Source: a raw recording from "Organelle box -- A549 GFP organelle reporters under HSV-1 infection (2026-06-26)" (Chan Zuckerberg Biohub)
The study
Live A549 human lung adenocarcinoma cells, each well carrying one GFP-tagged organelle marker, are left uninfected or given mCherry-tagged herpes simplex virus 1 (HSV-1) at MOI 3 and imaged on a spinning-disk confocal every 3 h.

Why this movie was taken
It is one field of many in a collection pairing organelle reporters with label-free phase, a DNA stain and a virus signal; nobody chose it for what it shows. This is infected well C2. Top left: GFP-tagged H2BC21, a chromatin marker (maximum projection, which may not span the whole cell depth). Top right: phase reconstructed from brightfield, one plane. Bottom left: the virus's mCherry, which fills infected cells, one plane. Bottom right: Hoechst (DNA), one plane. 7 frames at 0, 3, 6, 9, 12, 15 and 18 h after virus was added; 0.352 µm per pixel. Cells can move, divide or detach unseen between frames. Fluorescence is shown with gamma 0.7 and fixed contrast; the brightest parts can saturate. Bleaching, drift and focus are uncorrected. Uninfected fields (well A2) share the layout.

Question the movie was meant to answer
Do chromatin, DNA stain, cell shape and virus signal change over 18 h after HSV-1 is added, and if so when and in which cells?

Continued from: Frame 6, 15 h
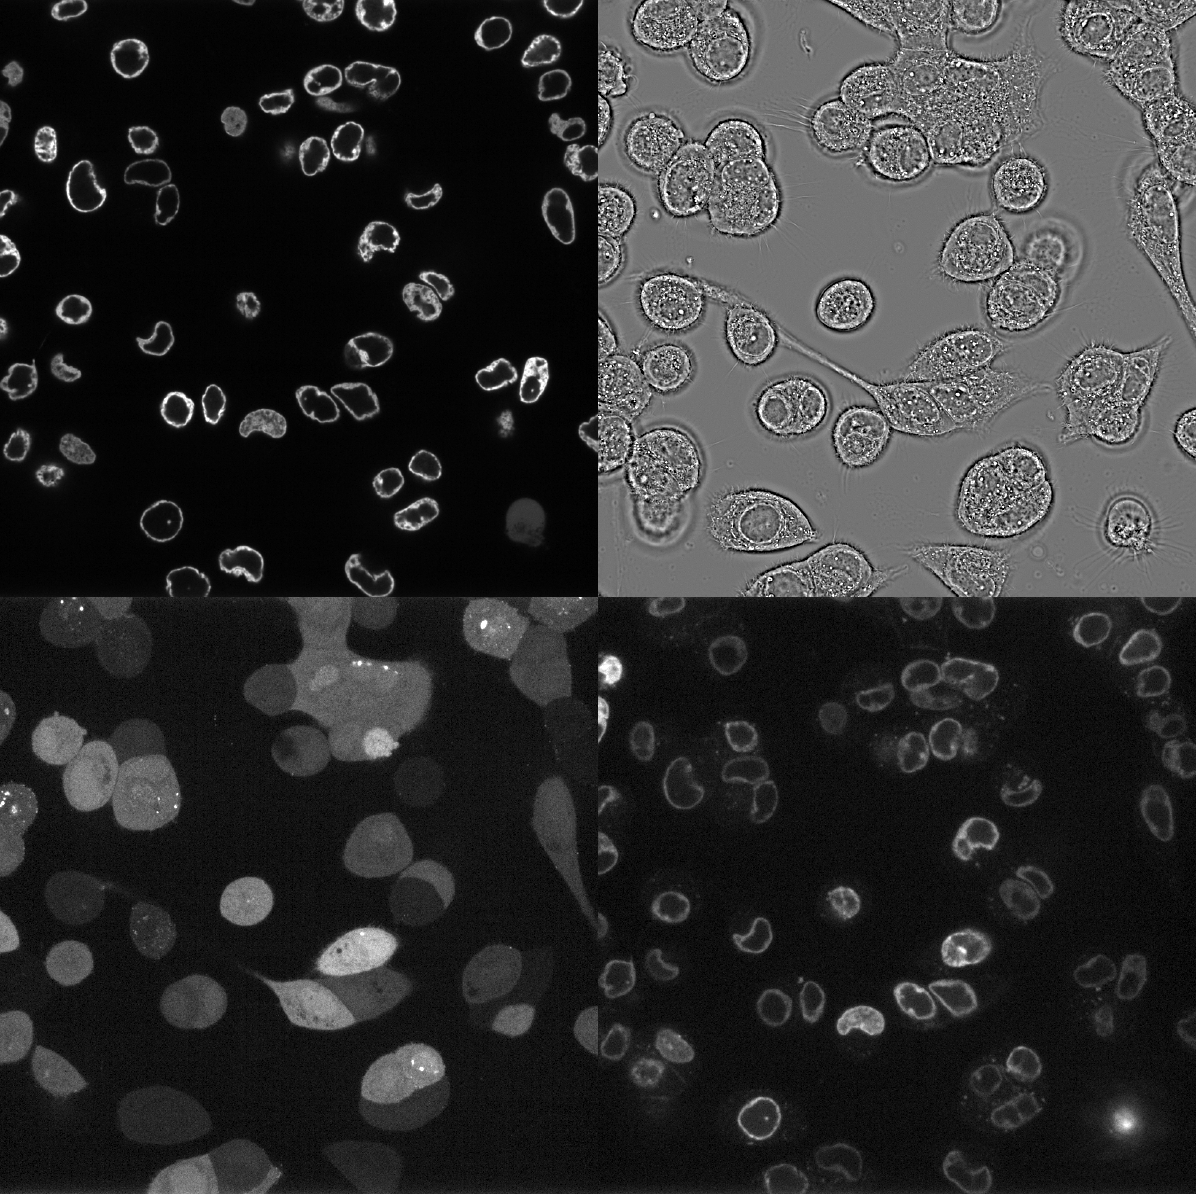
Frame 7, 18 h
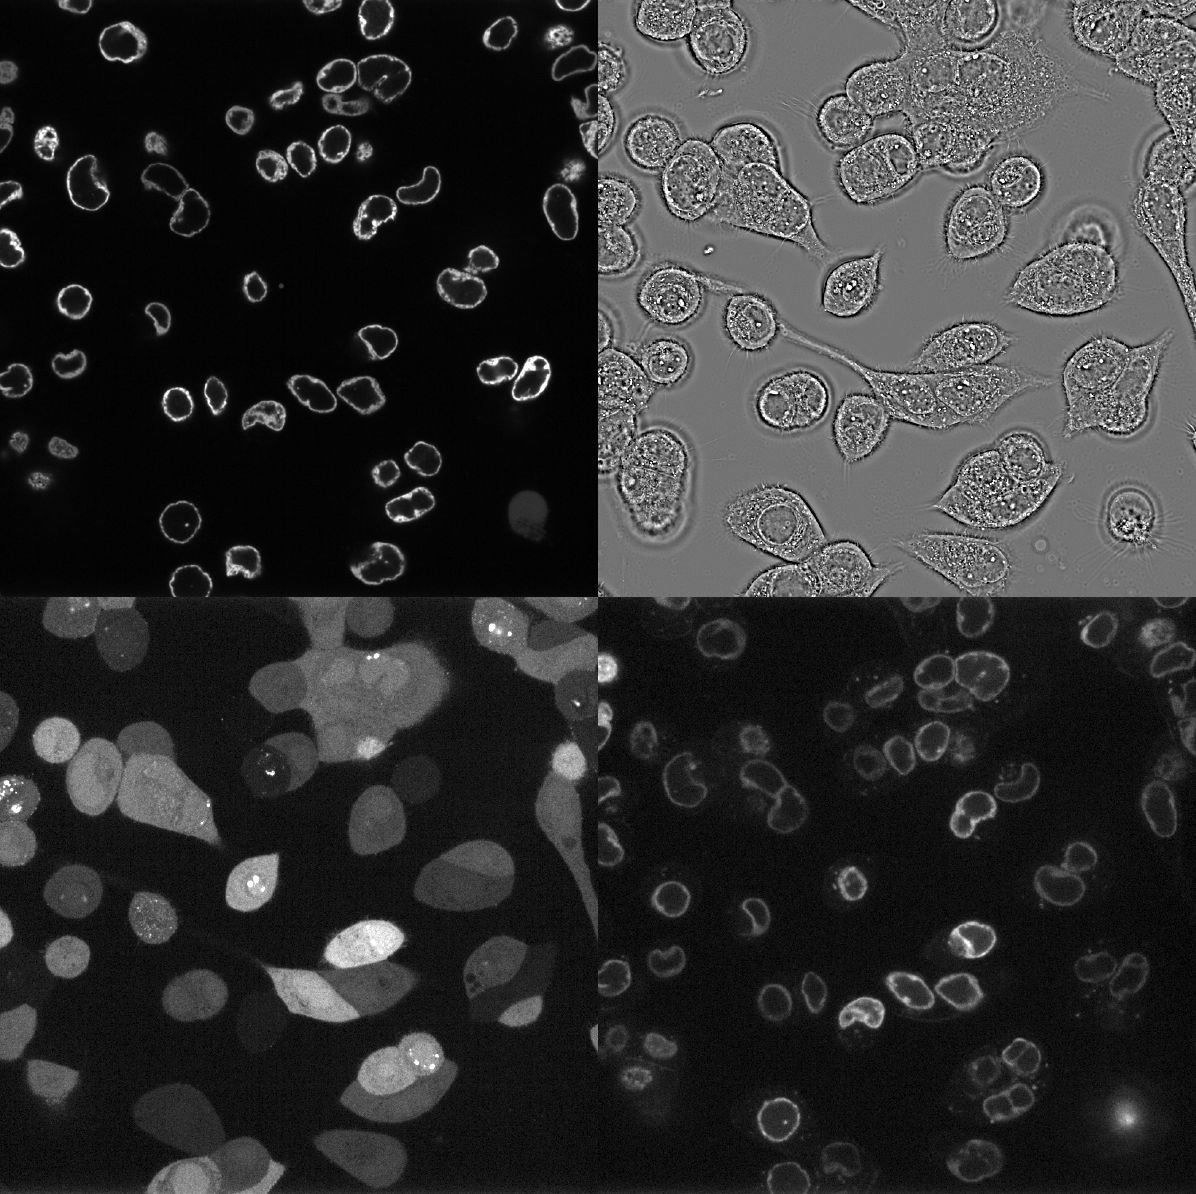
Infection is now close to saturating the field, and its main change is completion in the last cells. The kidney-shaped nucleus just below and left of the central pair, still mostly mottled at 15 h, has opened cavities as its cell gained faint mCherry. In a pair of cells to the central pair's upper right, the less advanced nucleus has also cleared to a rim. Small, coarsely mottled nuclei persist, mainly near the edges.

Several infected cells have respread. That upper-right pair has flattened, keeping two distinct mCherry levels. The borderless body in the first pair's group, the likeliest fused cell, has grown a pointed tail, with one even mCherry level around two touching rimmed nuclei. Rounding is therefore partly reversible, so it does not mean imminent death. The isolated teardrop cell has drawn out a tip again and shows a small rimmed nucleus, which argues against nuclear collapse; bright mCherry puncta in it are of unknown nature.

The central pair keeps its sharp border. The round body to its left still shows a boundary in phase, although its two halves now have nearly equal mCherry, so fusion remains selective. The shrivelled cell stays mCherry-negative; widespread lysis is not visible.

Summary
HSV-1 replicates in the nucleus, and in other work its growing replication compartments push host chromatin to the nuclear edge (PMC6832731). At 0 h these A549 cells formed a flat sheet with mottled H2BC21 and no mCherry. By 3 h one tightly joined pair made faint reporter, and its chromatin lined large cavities. By 6 h a few more cells were positive and retraction had spread, including among mCherry-negative cells. By 9 h about twenty cells were clearly positive, most with H2B and Hoechst in rims. By 12 h most of the field was infected, and by 15 h few nuclei remained uncleared. Between 9 and 12 h two groups became broad, evenly labelled bodies, probably by fusion, while other touching cells stayed separate. By 18 h more late nuclei had hollowed and several rounded cells had respread. Widespread lysis was not visible. The rims probably reflect replication compartments, but no label identifies viral DNA or capsids.

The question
The movie answers this largely. All four features change. Retraction begins in some cells by 3 h; bare area grows from about 3% of the field at 3 h to 11% at 6 h, 25% at 9 h and nearly 30% from 12 h. Chromatin hollowing and mCherry appear in the first pair at 3 h, in scattered cells at 6 h, across much of the field at 9 h and in most cells by 12–15 h. Hoechst follows H2B to the rim, except in the shrivelled, mCherry-negative cell. The 0, 6, 9 and 15 h frames show this best. In two uninfected fields cells stay spread, close their gaps, make no mCherry, keep mostly mottled nuclei and still divide; no mitotic figure is recognisable in this infected field. Retraction and hollowing therefore go with adding virus, although these fields share one uninfected well. Timing is limited by 3 h gaps, cell movement and reporter detection.

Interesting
1. Chromatin displacement and strong reporter are not locked in order. The elongated right-edge cell was cavitated with barely detectable mCherry at 12 h, then brightened more than tenfold, whereas another clearly positive cell was still mostly mottled at 9 h. Reporter delay or different infection programmes could explain this. I am fairly confident in the variation, less in its cause. Label ICP8 or viral DNA and image every 15 minutes.

2. Apparent fusion is selective. In the first pair's group, mCherry fell to about a quarter of the dimmer member's level between 9 and 12 h as it became one borderless body with its neighbour, while the central pair kept its border to 18 h. Similar brightness alone is not fusion: the round body left of the central pair evened out because its dim half rose, and a boundary remained. Local glycoprotein or contact differences may matter. Confidence is moderate. Mix differently labelled cells, add a membrane marker, and block gB or gD.

3. Rounding is partly reversible: cells respread by 18 h with rimmed nuclei. Infected cells may lose adhesion and then rebuild it. I am confident about respreading, and the uninfected fields make virus the likely cause of the rounding, but whether virus drives the respreading is open. Track adhesions and actin in infected and uninfected wells, with and without viral gene-expression inhibitors.

